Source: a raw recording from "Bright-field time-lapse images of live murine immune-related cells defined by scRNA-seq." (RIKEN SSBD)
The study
The depositors filmed single live mouse cells in bright field, then isolated each with an automated cell picker and profiled it by single-cell RNA sequencing, which gave its type. One set covers three cell lines; the other covers primary peripheral blood mononuclear cells (CD4+ T, CD8+ T and B cells).

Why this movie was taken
It is one of many recordings pairing a live cell's appearance with its sequenced type, and was not chosen for a particular event. It shows one primary CD4+ T cell. Images are greyscale transmitted light (Nikon Ti2-E, 20x objective), one focal plane; there is no fluorescent marker, and brightness is optical contrast that depends on focus. 30 frames, 1 min apart, 0 to 29 min. The field is a 32 x 32 µm crop, enlarged 4x to 400 x 400 pixels (0.08 µm per pixel as shown), so enlargement adds no real detail. Contrast is fixed; no frames were dropped or averaged. The crop appears re-centred on the cell in each frame (inferred), so travel across the dish cannot be read. No treatment or stimulus is recorded; medium, temperature and substrate are unknown.

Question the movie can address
What do the cell's shape, outline and internal texture look like over 29 min, and do they change?

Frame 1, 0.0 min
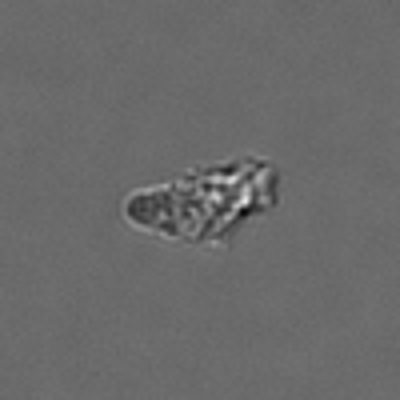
This CD4+ T cell is polarised rather than resting as a sphere: it is about 12 µm long and 5-6 µm across, and its two ends differ. One end is a smooth, rounded, fairly uniform cap. The other is broader and irregular, with creases and a small flap projecting beyond a pinched margin.

A circulating T cell is mostly nucleus in a thin shell of cytoplasm, bounded by a folded membrane over cortical actin. In other work, motile T cells push out an actin-rich front by Arp2/3-driven polymerisation, while myosin II contracts the rear and gathers it into a uropod, with the nucleus squeezed between. Chemokines, adhesion or simple confinement can trigger this shape, but no stimulus is recorded here.

One frame cannot say which end leads. The smooth cap could be a front lobe and the creased end a uropod, or the creased end could be ruffling forward. The coarse grain through the middle and creased end probably combines surface folds, organelles and nuclear edges, which bright field cannot separate. The intact outline argues against gross lysis, but early damage remains possible.

The recording can test whether this asymmetry persists, reverses or collapses. The crop follows the cell, but faint fixed texture in the background behind it could still reveal whether, and which end first, the cell travels.

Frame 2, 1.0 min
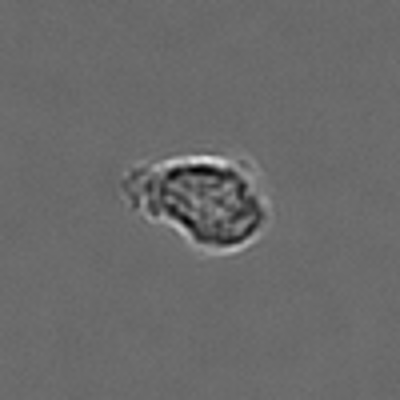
Within one minute the T cell has reshaped almost on the spot: its centre has moved less than 2 µm against the fixed background texture, while most of its volume has drawn into a compact, bean-shaped body about 8-9 µm long. A small, thin, crumpled appendage remains at the end where the smooth cap had been, making about 12 µm in all. The formerly creased end is now broad and rounded, its flap no longer visible and a notch in its margin. So the asymmetry persists, but its layout has changed.

Cortical actomyosin contraction could gather the body this quickly, while actin turnover dismantles one protrusion and builds another. The appendage may be a retracting remnant, a uropod or a new ruffle. The cell could also have rolled or turned between frames, swapping its ends without reversing polarity; its lack of travel does not exclude this.

The continuous bright-and-dark rim suggests a thicker, steeper-sided cell, though a focus shift would strengthen it too and could also explain the finer internal grain. The large, coordinated change favours a live, active cortex over passive damage, but does not prove it.

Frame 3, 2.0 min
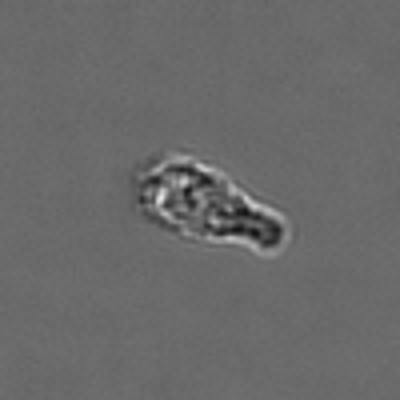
The T cell has stretched out again to about 12-13 µm, taking a tapered "hand-mirror" shape and moving off broad end first. A broad, coarse-textured end about 5-6 µm across lies where the crumpled appendage was, with a narrow, blunt, smooth-sided lobe where the rounded end was. Against the fixed background texture the whole cell has shifted about 8 µm toward the broad end, and the narrow lobe's tip has followed by about 6 µm.

In other work, migrating T cells extend a lamellipodium forward and retract a uropod behind (PMC2808253). This travel fits that layout: the appendage was probably a young front that widened as cell contents moved into it, while myosin II squeezed the opposite end into a tail. A narrow lobe that trails is unlikely to be a new leading protrusion. The lobe's strong, continuous rim and the broad end's weaker, broken rim could reflect thickness, tilt or focus.

Two large reshapings in two minutes, the second with directed travel and the outline still continuous, further support an active cortex. The nucleus cannot be identified in the new texture.

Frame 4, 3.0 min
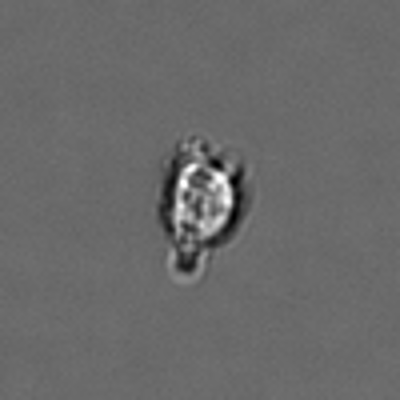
The T cell has stopped advancing and probably partly lifted off the dish. Most of its volume has gathered into a compact oval body, leaving a short, blunt knob about 2-3 µm long at one end and small, crumpled projections around the other. The cell has slipped back only about 3 µm. The knob keeps the dark core and pale edge of the earlier narrow lobe, so it is probably that lobe's shortened remnant, which fits a uropod-like tail. Its direction has swung by roughly 75 degrees, so the cell turned or rebuilt its axis.

Cortical myosin II contraction could draw the body together while actin ruffles at the opposite margin. The body now has a bright interior inside a dark border, yet the knob keeps its earlier contrast, so a uniform focus shift explains this poorly. Several rounded, slowly drifting cells filmed in the same study show this bright-centred pattern, which fits a body that has rounded up and risen while its tail stays low. Naive T cells elsewhere adhere only intermittently (PMC10562802).

Extension at 2 min and compaction at 1 and 3 min suggest repeated reshaping, though too few cycles are visible to call it rhythmic. The projections could instead be early blebs; whether they retract should help separate ruffling from injury.

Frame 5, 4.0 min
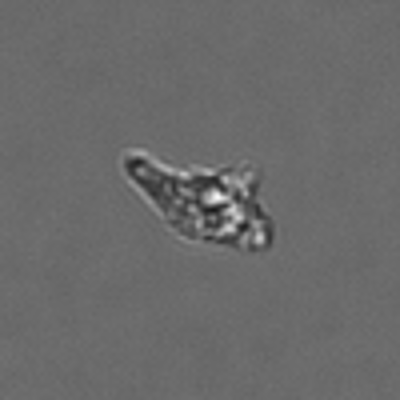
The T cell has been displaced by about 18 µm in one minute and has stretched out again to about 13 µm, with a smooth, tapering lobe trailing and small folds and rounded projections gathered at the leading end. That is fast for a T cell; adherent naive T cells elsewhere crawl at about 14 µm per minute (PMC10562802). Having probably lifted at 3 min, the cell may have been partly carried by fluid before it gripped again; rounded cells in sister films drift at up to roughly 15 µm per minute. Actin assembly probably extends one end while cortical myosin II tension squeezes cytoplasm along the axis. The bright inner rim has gone, as expected if the body has settled and thinned, though focus may contribute.

The smooth lobe shares the knob's dark core and pale edge, but points about 120 degrees away. The knob may have swung round and lengthened, or been reabsorbed as a new lobe grew; one-minute sampling cannot decide. The lobe now lies away from the direction of travel, which favours a tail, though passive transport would weaken that argument.

The projections have redistributed without ballooning, which mildly favours folding or ruffling over injury blebs. Extension has now followed compaction twice, but faster changes could be missed between frames.

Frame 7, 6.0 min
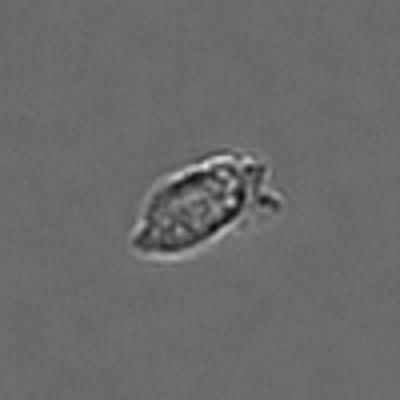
The T cell pushed out a very thin membrane sheet and then turned sharply toward it. By 5 min a faint, dome-edged veil, about 3-4 µm across, had spread from one side of the creased end while the smooth lobe became blunter; the cell still moved about 12 µm along its earlier line. By 6 min the veil is gone and a smooth, almond-shaped body about 10-11 µm long carries a small crumpled appendage there and a short point opposite. In that minute the cell travelled about 9 µm toward the veil's side, a change of course of roughly 90 degrees.

The veil's weak contrast suits a thin, organelle-poor lamellipodium built by Arp2/3-driven actin assembly, and the turn makes the creased end the front. The appendage is therefore probably the collapsed sheet, not a trailing uropod. A short-lived bleb is also possible, weakening my 4 min argument against ballooning.

This compact body is dark inside a bright rim, opposite to 3 min, yet the cell is now crawling front first, so compaction alone does not mean it has lifted. Height or focus probably sets the contrast. The body outline remains continuous, so nothing shows lysis.

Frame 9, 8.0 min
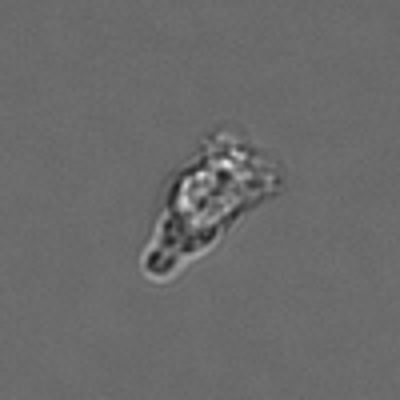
The T cell is crawling fan first, with a clear front and tail. By 7 min it had stretched from 10-11 to about 13-14 µm: the short point became a blunt, smooth lobe, while the end with the crumpled appendage broadened into a coarse region. By 8 min its body has bulged and the lobe has narrowed into a rounded knob about 2-3 µm wide; opposite, a thin, ragged-edged fan spreads 5-6 µm across. The cell moved about 7-8 and then 10-11 µm in the two minutes, each time toward the coarse end, and the knob end followed.

The fan probably reflects renewed Arp2/3-driven actin protrusion, while myosin II may be squeezing the knob into a uropod. This arrangement has kept its sides since 6 min despite a modest axis turn, and travel with the knob behind makes a leading pseudopod there unlikely, though a rear bleb remains possible. The pace is close to the 10 µm per minute or more that T cells reach in lymph nodes (PMC4865483).

The body's bright interior beside the dark-cored knob suggests they sit at different heights; the nucleus may fill that bulge, but cannot be identified.

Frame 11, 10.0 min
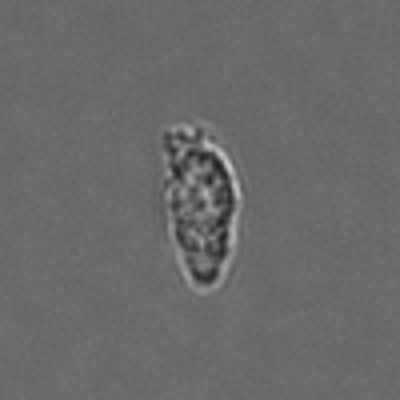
The T cell slowed while its fan collapsed, then set off again on a new heading and took its knob back into the body. By 9 min it had advanced only 4-5 µm and shortened from about 13-14 to 11-12 µm into an angular body with the knob still pinched off. By 10 min it had gone a further 9 µm and become a smoother, tapered ellipse about 13 µm long, with a 2-3 µm crumpled cap where the fan had been, its axis turned by roughly 45 degrees.

Loss of Arp2/3-driven actin assembly probably let the fan fold back and cost the cell speed. The rear tip moved forward about 8 µm as the knob vanished, so the rear followed the advancing cell, while easing of the contracted neck probably let cytoplasm refill it. The path bent in the same sense as the axis, which favours steering by an off-axis front over passive rotation.

At 9 min the knob went from dark-cored to bright without losing its form, so the dark core I used to track it at 3 and 4 min is unreliable: height or focus can flip it. The front and tail have kept their relative sides since 6 min, favouring stable polarity over repeated reversal.

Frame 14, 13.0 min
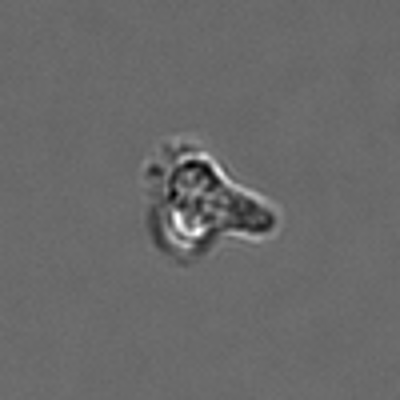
The T cell steers by pushing its front out sideways and then swinging its path and body into line. By 11 min it had crawled about 11 µm straight on, but its creased front had bent into a lobe reaching 3-4 µm to one side, next to a faint, separate veil. In the next minute it almost paused, moving less than 4 µm, as the axis turned 20-30 degrees toward that lobe; by 13 min it had turned another 20-25 degrees and moved about 8 µm on the new heading, some 65 degrees from the old one. Local Arp2/3-driven actin growth could choose the new direction before the rear follows; in neutrophil-like cells, pseudopods enlarge during turns and blocking Arp2/3 makes turning rarer (PMC5614560). Simple tumbling would not redirect the path.

The rear was narrow at 11 min, broad and angular at 12, and by 13 min again a smooth lobe about 3 µm wide, as renewed myosin II squeezing of a uropod would produce. The cell compacted from about 13 to 11-12 µm, keeping a faint, ragged front fringe.

One flank now bulges, with a bright crescent inside a dark border while the tail keeps its ordinary contrast. That part has probably lifted or thickened, perhaps around the nucleus, though a bleb cannot be excluded.

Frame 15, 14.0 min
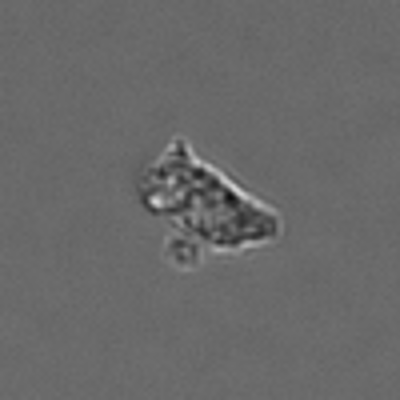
The T cell has flattened and redistributed its lifted body while crawling 7-8 µm straight along its axis. The flank bulge is gone, and the cell is now an angular wedge about 12 µm long, with a 5-6 µm front and a blunt rear that has widened just behind its tip. Cytoplasm probably flowed back into the tail as its myosin II squeeze eased. The ragged fringe has become a broad front with one pointed corner and a rounded lobe; the straight edges suggest a cortex pulled taut between corners, perhaps held by adhesion.

A faint, round body about 2 µm across now sits beside the flank where the bulge was, with no clear bridge to the cell. The patch of dish it occupies was empty at 13 min, so it was not debris already resting there. It could be a bleb or retracting protrusion joined by a neck too thin or out of focus to see, a shed membrane fragment, or a drifting particle. Its position makes the bleb I could not exclude at 13 min more plausible. The main outline still shows no collapse; whether this body is reabsorbed or left behind should help decide.

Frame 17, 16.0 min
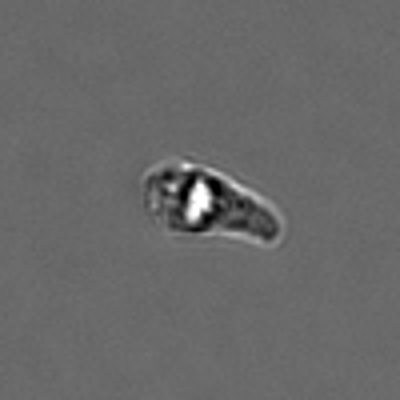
The T cell has withdrawn its front's side projections, then squeezed its rear into a tapered tail while the body heaped up behind the front, crawling on steadily at 6-7 µm per minute. By 15 min the pointed corner and separate lobe had merged into a compact, grainy front, with the rear still broad and angular. By 16 min the rear had narrowed to about 3 µm, as myosin II contraction of a uropod would produce, with length near 12 µm and the axis hardly turned. Front and rear tips advanced equally, so the narrowing moved contents without lengthening the cell.

A very bright transverse patch, about 2 by 4 µm within a dark border, now lies where the body is widest. Tail and front keep ordinary contrast, so this part has probably domed and focuses light like a lens, perhaps with cytoplasm or nucleus pushed forward; a fold or local bleb is possible.

The round body was gone by 15 min. The cell had moved less than 7 µm, so the place where the body had lain was still in view, beside the cell, and empty: it was not simply left behind on the dish. Reabsorption of a bleb or protrusion now looks likeliest, though it could have floated out of focus or slipped under the cell.

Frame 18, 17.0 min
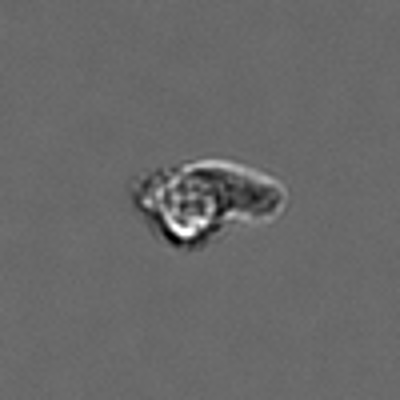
The T cell has let its domed body swell out to one side just behind the front, while its tail relaxes and widens. The transverse patch has given way to a rounded bulge about 4-5 µm across, with a bright crescent and dark border along its outer edge and a grainy interior. The tail has broadened from about 3 to 4 µm, with a concave corner where it meets the bulge. The front has shrunk to a crumpled fringe about 2 µm long.

Myosin II contraction in the rear probably pushed contents forward, and a softer stretch of cortex then yielded sideways as the tail's grip eased. The bulge's size would suit a mouse T-cell nucleus displaced off axis, but its edge cannot be told from a membrane fold. Its grain argues against a freshly formed, organelle-poor bleb, though out-of-focus rings could imitate grain. The bulge now reaches the outline, so the fold I allowed at 16 min looks less likely than real doming.

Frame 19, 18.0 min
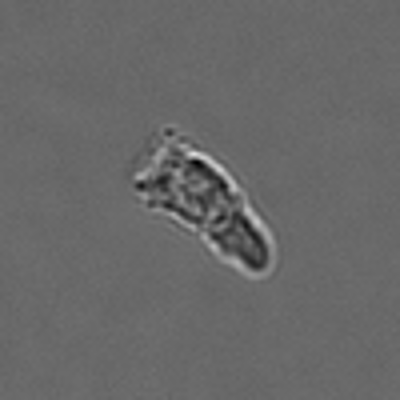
The T cell has taken its side bulge back into the body, stretched out again and turned away from the bulged side, much as a flank bulge flattened into a broad-fronted wedge between 13 and 14 min. The bright crescent is gone and the cell is about 13-14 µm long, with contents lying along its axis. The crumpled fringe has opened into a front 4-6 µm across, straight-edged between two corners tipped by small dots, probably folds or short protrusions. Renewed Arp2/3-driven actin growth could spread this front while cortical tension returns the displaced cytoplasm, and perhaps nucleus, to the midline; retraction of a bleb would look similar.

The axis has turned by roughly 50 degrees, and the cell has crawled about 9 µm on a course about 30 degrees away from its previous one, also away from the bulge. The bulge therefore did not become a new front, which favours displaced contents over a steering protrusion.

A shallow waist now separates the coarse body from a smooth tail 3-4 µm wide, probably a myosin II-squeezed uropod. The small ring at the waist could be a vesicle, membrane fold or nuclear edge.

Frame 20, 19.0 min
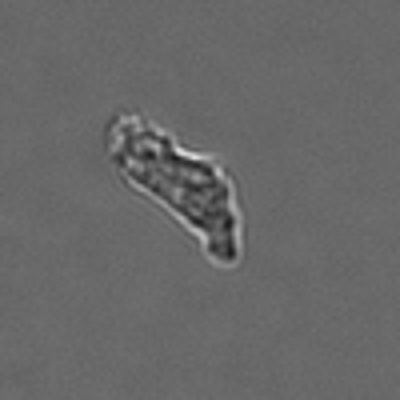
The T cell has lengthened from about 13-14 to 14-15 µm while crawling nearly 9 µm and feeding its tail into the body. Coarse contents now fill what was the front part of the tail, and the waist lies closer to the tip, leaving a stub about 3 µm wide and 2-3 µm long. The rear tip itself advanced about 8-9 µm, so the tail shortened while sliding forward. Myosin II contraction in the uropod probably pushed cytoplasm ahead of it, although relaxation of the old waist could add some backflow.

The front has traded width for reach: its two corners and their dots have gone, and it is now a rounded lobe about 4 µm across with a faint fringe, about 9 µm ahead of its previous position. Arp2/3-driven actin growth has probably concentrated there, and such quick loss suits the dots being folds or short protrusions.

The stub bends away from the body axis by roughly 40 degrees, and one flank is straight while the other is angular. The tail is not fixed to the dish, so drag from weak adhesion or uneven cortical tension would explain the bend better than a firm anchor. The small ring at the old waist is no longer distinct, which leaves its identity open.

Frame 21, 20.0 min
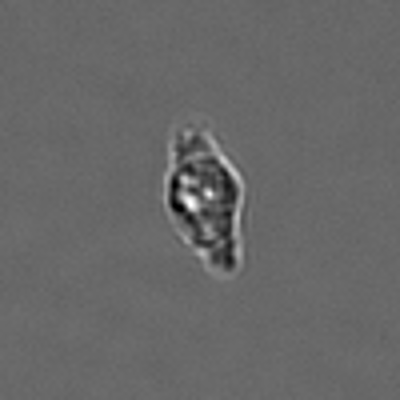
The T cell has pulled its contents into a compact, domed body without pausing, crawling 8-9 µm while shortening from 14-15 to about 12-13 µm and keeping a thin front and the same stubby tail. Cortical myosin II contraction probably gathered the body to about 6 µm wide as the long front lobe withdrew. A pale, dome-edged veil about 1 µm deep now rims the front, so Arp2/3-driven actin growth probably continues there, though a bleb could look similar.

The axis has turned roughly 30 degrees, bringing the body nearly into line with the tail stub, which kept its form and orientation. The rear tip moved forward about 10 µm, so the tail did not act as a fixed pivot. The course hardly changed, so the body axis has probably realigned as the old lobe shrank and growth shifted along the front.

A dark, rounded border about 5 by 7 µm now lies partly inside the outline, with an arc separating it from the front. It could be the nucleus or a thick body above a flatter margin. Its bright spots could be vesicles, but lens-like focusing by the dome is just as likely.

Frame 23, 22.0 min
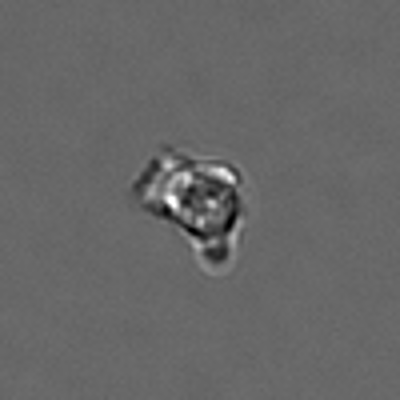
The T cell tried out a second front from one flank while its old front shrank away, yet it kept crawling along its old line. At 21 min both fronts were present, the old one reduced to a pointed, veil-like remnant 2-3 µm long and the new one a low, ragged fringe. By 22 min the remnant was gone and the fringe had become an angular front 4-5 µm across, aimed well to one side, roughly 60 degrees from the old direction. Through both minutes the cell moved about 8 µm per minute on an unchanged course, so the new front has not yet redirected it.

In neutrophils, a front raises membrane tension, which limits actin assembly elsewhere and prevents secondary fronts (PMC4900667). Similar competition, with Arp2/3-driven growth at one site starving another, probably operates here. The overlap and the steady course make simple body rotation unlikely.

The tail stub outlasted the change, rounding into a knob about 2 µm wide that slid along behind, so the rear appears more stable than the front. A bright crescent near the lost front probably marks a domed shoulder or a retraction bleb. The grainy, dark-bordered body persists behind the new front, but still cannot be called nucleus.

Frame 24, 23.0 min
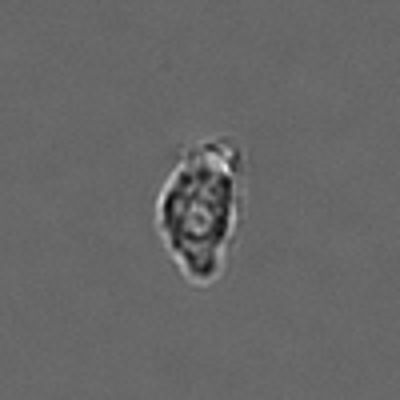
The T cell has abandoned the flank front it built by 22 min and steered the other way, slowing to about 6 µm as it did so. It is again organised along one straight axis, with a crumpled cap about 3 µm across almost opposite the tail. The cap lies near the shoulder where the bright crescent was, and the course has bent roughly 40 degrees away from the flank front, so Arp2/3-driven growth probably resumed near the older front and won. The flank front could have slid round to the new position, but the path never turned toward it and the tail hardly turned, so the cell did not simply rotate as a whole.

The pinched neck has opened and the knob now tapers into a body about 11-12 µm long, as easing of myosin II tension would allow, while the rear tip crept forward about 5 µm. The domed highlights have faded, suggesting a flatter, more even body, though focus may contribute. A ring about 2 µm across with an arc behind it could be a vesicle, a nuclear feature or a diffraction ring.

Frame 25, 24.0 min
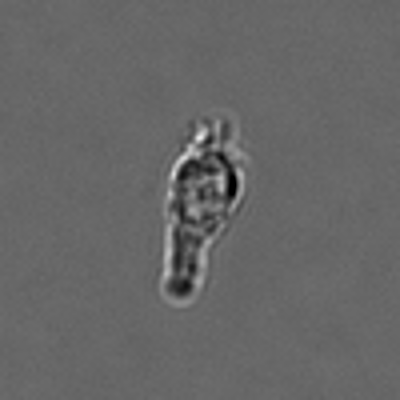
The T cell has sped up to about 10 µm in a minute and sorted itself into a rounded body and a long, drawn-out tail, stretching from about 12 to 15 µm while its axis barely turned. Its front tip advanced about 12 µm but its rear tip only about 8, so the tail lengthened because the rear lagged. Coarse contents now fill a body about 5-6 µm wide behind the front. The tapered stub has become a parallel-sided tail about 3 µm wide and 5-6 µm long, ending in a smooth, dark knob. The rear was sliding, so no firm anchor held it over the minute; drag from weak adhesion could have stretched it, with myosin II around the uropod squeezing cytoplasm forward.

The front cap has opened into two short projections spanning about 4 µm, consistent with renewed actin-driven ruffling. Travel straight along the new axis confirms that the cap, not the lost flank front, now leads.

One flank now bulges, with a very dark border beside a bright inner band, so the body has probably domed there, perhaps around the nucleus. The small ring is no longer distinct, making a diffraction feature or passing fold at least as likely as a stable organelle.

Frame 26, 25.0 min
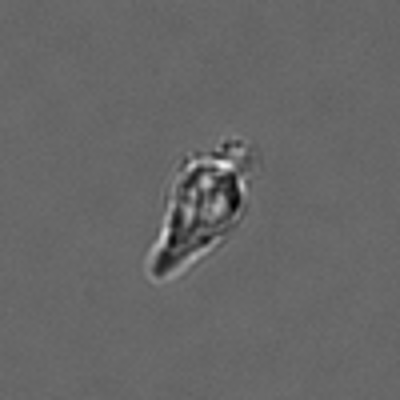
The T cell has retracted most of its long tail while crawling about 9-10 µm, shortening from about 15 to 13 µm, including its front tuft. The parallel-sided tail and round knob have become a smooth taper ending in a blunt tip 2-3 µm wide, continuous with a body still about 6 µm across. The rear tip moved about 11 µm and the front about 9, so the rear caught up, as myosin II contraction of the uropod would produce; backflow into a relaxed tail may have helped shape the taper but does not explain this.

The two front projections have shrunk to one small, dotted tuft beside the domed flank, with only a low trace of the other, so actin assembly probably now favours that side. The axis and the course have both turned roughly 20 degrees toward it, with the tail swinging in line, which supports steering rather than rotation on the spot.

The flank's dark border persists, so the doming has outlasted the tail's shortening. A bright arc separates body from tuft, probably the steep edge of thicker contents, possibly nuclear.

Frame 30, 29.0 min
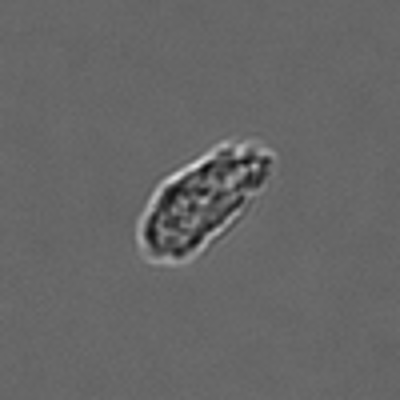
The T cell crawled on with fresh bursts of speed, pinched its tail into a knob, then took that knob back in as it slowed and swung to a new axis. At 26 min, after a 14 µm step, a thin, veil-like margin wrapped the front and one flank, probably Arp2/3-driven lamellipodium around thicker contents. By 27 min it had narrowed to a folded, high-contrast spike, while a tight neck isolated a knob 2-3 µm wide, as myosin II contraction of a uropod could produce; the step was about 8 µm.

By 28 min, after another 14 µm, a broad fan had formed with a pointed corner to one side. The axis then turned toward that corner by roughly 20-30 degrees at 29 min. The cell moved less than 4 µm in that minute, but toward the corner, repeating the front-first order and near-pause seen at 11-13 min and supporting steering over rolling.

The cell ends about 13-14 µm long, with a broad, rounded rear and a crumpled front 3-4 µm across. The rear tip advanced only about 4 µm as the knob disappeared, so relaxation of the neck probably absorbed it more than retraction did. The tail is longer-lived than the fronts but not permanent. Front-first travel has outlasted every shape since 5 min, the outline is intact, and the nucleus remains unresolved.

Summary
This CD4+ T cell crawled across the dish while continually rebuilding both ends. The crop follows it, but the fixed texture of the background shows its travel: from 5 min it covered about 200 µm of path, 155 µm net, averaging 8.4 µm per minute (range about 4-14). Throughout that time the thin, folded end led and the smooth end trailed. By analogy with other T cells, Arp2/3-driven actin growth probably pushed out the front while myosin II squeezed the rear into a uropod. Neither molecule was imaged.

In the first 3 min it reshaped with little net travel. At 3 min its body rounded and turned bright-centred, like rounded cells in sister films, then it was displaced about 18 µm in one minute; it probably lifted and was partly carried before gripping again. It turned sharply toward a thin veil at 5-6 min, and later steered at 8-13, 17-18, 22-25 and 28-29 min. A flank front formed at 21-22 min but never redirected the cell and was gone by 23 min. The tail slid forward throughout: it lagged and lengthened at 24 min, caught up at 25, pinched into a knob at 27 and was absorbed by 29 min. The outline never collapsed, which fits a live, active cortex.

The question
The movie answers clearly for shape and outline: both change almost every minute. Whole length ranges from about 10-11 µm (22 min) to 15 µm (19 and 24 min), and the outline from almond-shaped (6 min) to tailed (16 min), stubby at both ends (20 min) and broad-reared (29 min). The rear is usually smooth and the front folded or veil-like.

It answers only partly for internal texture. The grain and bright patches change (compare 3, 6, 16, 20 and 29 min), but focus, height and surface folds all contribute, so nucleus and organelles cannot be identified. Migration can be recovered relative to the background, assuming that texture is fixed; it stays still to within about 1 µm per minute in a sister film of an immobile cell.

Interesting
1. The cell is elongated and motile without a recorded stimulus, whereas three other CD4+ T cells from the same study stay nearly round for almost all of their films (length about 1.1 times width, against 1.9 here). Chemokine triggers stable polarity in naive T cells, and serum a transient one (PMC10562802); adhesion, handling or a memory-like state could also explain this. The shape and travel are certain, the cause unknown. Its paired transcriptome (Cd44, Sell, Ccr7) and films on non-adhesive versus ICAM-1-coated dishes would help.

2. Front growth to one side preceded turns of both axis and path (5-6, 11-13 and 28-29 min), and the cell nearly paused in the later two. The tail outlasted a competing front (21-23 min). A stable rear may hold polarity while fronts explore. Confidence is moderate to good for steering, lower for cause, because there are few events. F-actin and myosin reporters at 5 s intervals, and Arp2/3 or ROCK inhibition, could test this.

3. Bright domes appeared in the body or flank (13, 16-17 and 20 min) and faded within a few minutes while crawling continued at 6-9 µm per minute, unlike the whole-body change at 3 min, which came with a stall and a jump. Local domes may be nuclear displacement, blebbing or lens-like focusing; the 3 min change may be brief loss of adhesion. Confidence in either is low. Reflection imaging of contact, with a live DNA dye, a membrane marker and z-stacks, would separate them.

